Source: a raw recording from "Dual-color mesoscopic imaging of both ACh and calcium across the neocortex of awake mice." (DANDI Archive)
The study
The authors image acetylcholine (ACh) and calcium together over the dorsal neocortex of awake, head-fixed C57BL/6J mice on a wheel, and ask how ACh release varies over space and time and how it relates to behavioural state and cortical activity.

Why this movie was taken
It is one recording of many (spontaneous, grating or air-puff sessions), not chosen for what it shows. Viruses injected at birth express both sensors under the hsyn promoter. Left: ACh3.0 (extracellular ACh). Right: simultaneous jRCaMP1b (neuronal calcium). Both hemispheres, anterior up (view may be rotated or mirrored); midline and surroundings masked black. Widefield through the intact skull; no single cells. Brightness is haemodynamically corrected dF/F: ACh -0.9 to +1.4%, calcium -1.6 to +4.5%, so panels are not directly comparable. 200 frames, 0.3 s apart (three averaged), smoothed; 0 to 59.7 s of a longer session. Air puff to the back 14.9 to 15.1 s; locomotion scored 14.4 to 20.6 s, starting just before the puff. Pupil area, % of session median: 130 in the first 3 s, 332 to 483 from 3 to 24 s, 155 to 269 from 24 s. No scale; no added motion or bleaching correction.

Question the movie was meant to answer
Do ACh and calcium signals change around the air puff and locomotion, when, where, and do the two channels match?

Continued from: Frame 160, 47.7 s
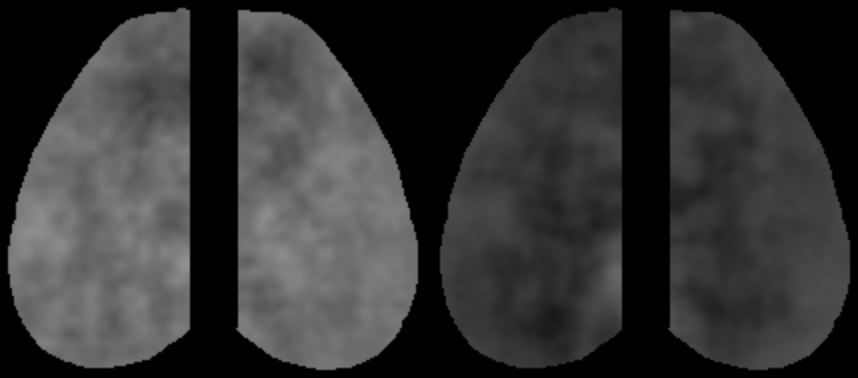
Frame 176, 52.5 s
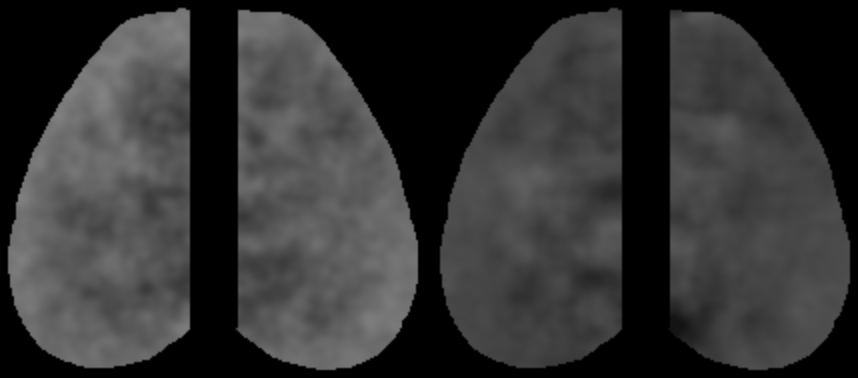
Posterior cortical neurons activate briefly twice without a matching acetylcholine rise, suggesting that this region does not need the shared drive of the earlier bursts. Both events are single-frame rises from a calcium level that is otherwise slightly below reference. At 48.6 s jRCaMP1b reaches about +0.7 to +0.9% dF/F at its peak in probable medial visual and retrosplenial cortex of one hemisphere, and it is below reference again by 48.9 s. At 51.0 s a second small rise centres on probable retrosplenial cortex, nearly as strong across the midline. ACh3.0 stays near reference there, with medial frontal cortex still slightly low. Local recurrent or thalamic input could drive these cells, though rises this brief beside the unstable posterior midline could equally include motion or residual blood signal.

Calcium then falls by 51.3 s across frontal and parietal cortex on both sides, to about 1% below reference, and the retrosplenial site that had just been active is among the lowest regions by 51.9 to 52.2 s. Brief inhibition, withdrawn drive or delayed local blood volume could all follow the activity there. By 52.5 s calcium has partly recovered, while acetylcholine sinks modestly in medial and parietal cortex.

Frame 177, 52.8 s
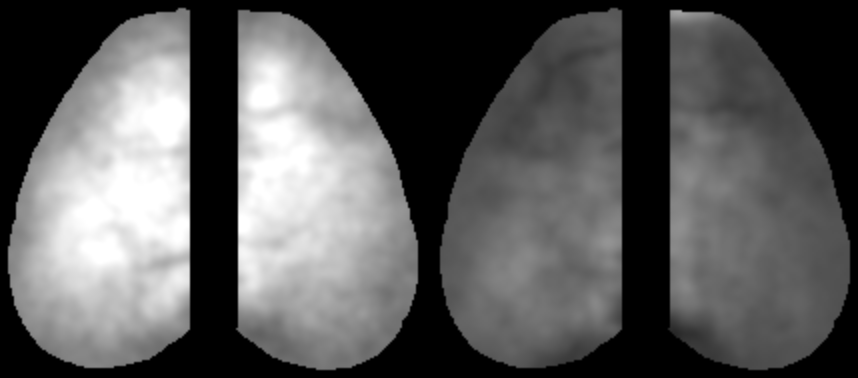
Acetylcholine surges across most of dorsal cortex within 0.3 s, without a puff or scored running, and neurons join only modestly. ACh3.0 jumps by about 1% dF/F on average, and about 1.5% in medial frontal, parietal and probable somatosensory cortex, to the display ceiling on both sides. It reaches farther laterally in one hemisphere and is weaker at the anterior, lateral and posterior margins. This saturated area extends beyond the frontal foci noted at the puff, so strong release does not require that stimulus.

jRCaMP1b rises by about 0.7% on average and 1.3 to 1.5% in parietal and medial posterior cortex, but from below reference, so it reaches only about +1%. Lateral frontal cortex changes little and the posterior midline corner stays low. Calcium rises less relative to acetylcholine here than at 32.7 s or in any earlier burst. Basal forebrain cells probably fire synchronously in a brief arousal or unscored movement, with little cortical recruitment. Vessel-like dark lines in both channels and a bright anterior calcium edge suggest that brain motion contributes, but they explain the broad ACh3.0 rise less well.

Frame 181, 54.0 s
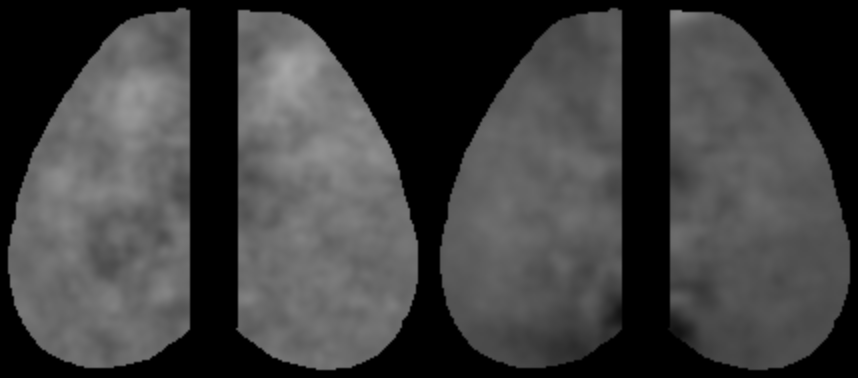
Acetylcholine release ends quickly, and the delayed strong neuronal burst that could still have followed does not come. ACh3.0 loses roughly half its rise by 53.1 s, then declines more slowly through 53.7 s to near reference by 54.0 s. Medial parietal cortex is then slightly low, while small lateral frontal excesses remain on both sides, resembling the 36.6 s pattern. Cholinergic firing probably stops almost at once, leaving acetylcholinesterase and sensor unbinding to shape the tail, although motion or residual blood signal may have added to the abrupt peak.

Neurons do not surge. At 53.1 s jRCaMP1b holds about +0.7% to +0.9% dF/F in parietal and about +0.6% in probable somatosensory cortex on both sides, while lateral frontal cortex simply stays slightly below reference, where it was before the surge. The surge therefore neither excites nor clearly suppresses lateral frontal neurons, and there is no sign that acetylcholine recruited inhibition there. These differences largely fade by 53.7 s, and vessel-like lines at 53.1 s keep vascular artefact possible. Low calcium patches then deepen at the unstable posterior midline by 54.0 s, without a matching ACh3.0 trough.

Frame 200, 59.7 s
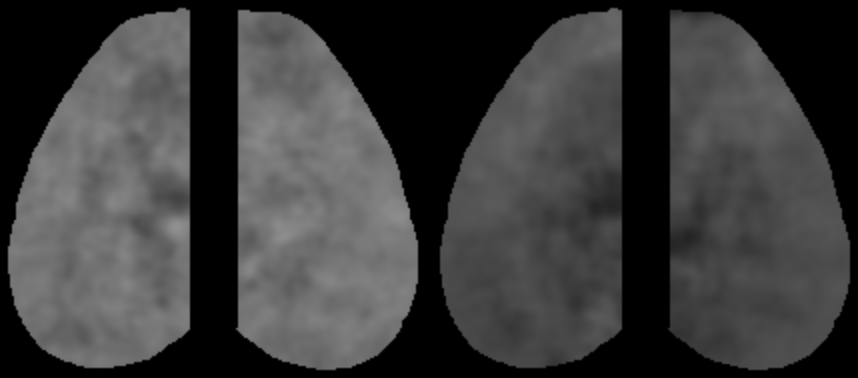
Acetylcholine release restarts without the puff or scored running, then cortex quietens again. From 54.3 to 54.9 s ACh3.0 rises to about +0.5 to +0.8% dF/F, strongest in frontal cortex on both sides and extending into somatosensory cortex. The lateral frontal excesses at 54.0 s were therefore probably its beginning, not just the previous tail. Calcium rises with it to +0.5 to +0.8% in frontal, parietal and somatosensory cortex, but not in retrosplenial cortex, so frontal neurons do take part.

Acetylcholine is back near reference by 55.8 s. At 56.1 s retrosplenial calcium rises alone, by about 1% on both sides, repeating the 51.0 s event without an acetylcholine match. Acetylcholine dips at the paired frontal sites by 56.7 s. Neurons quieten later and elsewhere: jRCaMP1b troughs at 57.9 s and again at 59.1 s in medial parietal and retrosplenial cortex, while ACh3.0 stays near reference. A small medial parietal dip shared by both channels at 59.7 s suggests residual blood signal.

Across this minute the channels rise and fall together more than they separate, most tightly before the puff; they match least in the depressed period after the run, and the size of the calcium rise per acetylcholine burst varies several-fold. With one puff inside one run, their effects cannot be fully separated.

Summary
Dorsal cortex combines local neurons, reported by jRCaMP1b, with cholinergic axons, mainly from the basal forebrain, whose release ACh3.0 reports. In this minute acetylcholine came in brief bursts, usually back near reference within 1 to 2 s, even while the pupil stayed wide. Before the puff, both systems rose together near 0.3, 2.4, 6.0 and 9.9 s: acetylcholine along medial frontal to parietal cortex, calcium most strongly in parietal, retrosplenial and probably medial visual cortex and about half as much or less in frontal cortex. The broadest joint activation came at 15.0 s, with puff and running. Parietal acetylcholine was near reference by 16.8 s, with a small frontal excess lasting through the run, whereas calcium stayed raised, dropped briefly at 17.7 s, rebuilt at 18.9 s and collapsed around the end of running (20.4 to 21.0 s). Both signals then sat below reference until about 32 s, acetylcholine lowest at 25.5 s and again near 28.5 s, with mismatched waves. Acetylcholine jumped at 32.7, 38.1 and 52.8 s; calcium rose each time, but by unusually little at 32.7 and 52.8 s. Calcium sank broadly at 43.8 and 47.7 s with little acetylcholine change. The two signals share much of their timing (correlation about 0.75), probably through common arousal drive, but the strength of cortical recruitment and the slow levels are set partly separately.

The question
Largely answered for timing, partly for cause. Both signals change around the puff and running. They begin to rise at 14.4 to 14.7 s with running onset, before any puff response: acetylcholine to about 0.7% dF/F in medial frontal cortex, calcium to about 1.4% in parietal cortex. At 15.0 s both reach the display ceiling, acetylcholine in medial frontal foci and calcium in parietal and probable trunk/hindlimb somatosensory cortex. By 16.8 s they diverge: acetylcholine is near reference outside frontal cortex while calcium remains about 1.7% up, and calcium falls as running ends. In another recording of the same mouse, a puff without running gave a similar joint jump, but calcium was back at reference within about 1 s, so the puff is enough for the onset and running probably sustains the calcium plateau. The channels therefore match in onset, only partly in place and poorly in duration. This is one trial of each, so touch, startle and stepping remain mixed at the peak. Similar bursts without either (6.0, 9.9, 52.8 s) show that neither is required. Motion or residual blood signal may contribute: in uncorrected two-photon recordings, GFP alone rose by about 1% at running onset [PMC12119086].

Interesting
1. The calcium rise per acetylcholine rise varies several-fold, from about 0.8 at 52.8 s and 1.0 at 32.7 s to about 4 to 5 at 9.9 and 15.0 s. Cortical state may gate recruitment, or cholinergic inhibition may cancel excitation in the summed signal. Moderately sure of the variation, unsure of the cause. Test: image basal forebrain axons and interneurons with face video, and repeat with an ACh-insensitive sensor.

2. Acetylcholine shifts from medial cortex (32.7 s) to frontal, then lateral frontal cortex (35.1 to 36.6 s), keeps a frontal excess during the run, and fades front to back after 6.0 s but not after the puff. Separate basal forebrain groups may act in turn. Low to moderate confidence. Test: cluster patterns across sessions; record or silence projection-defined groups.

3. Posterior midline calcium troughs often follow activity (4.2, 10.8, 21.0, 51.9 s). They could be inhibition, withdrawn drive or delayed blood volume. Low confidence in a neural origin. Test: electrophysiology there, with a calcium-insensitive red fluorophore as control.

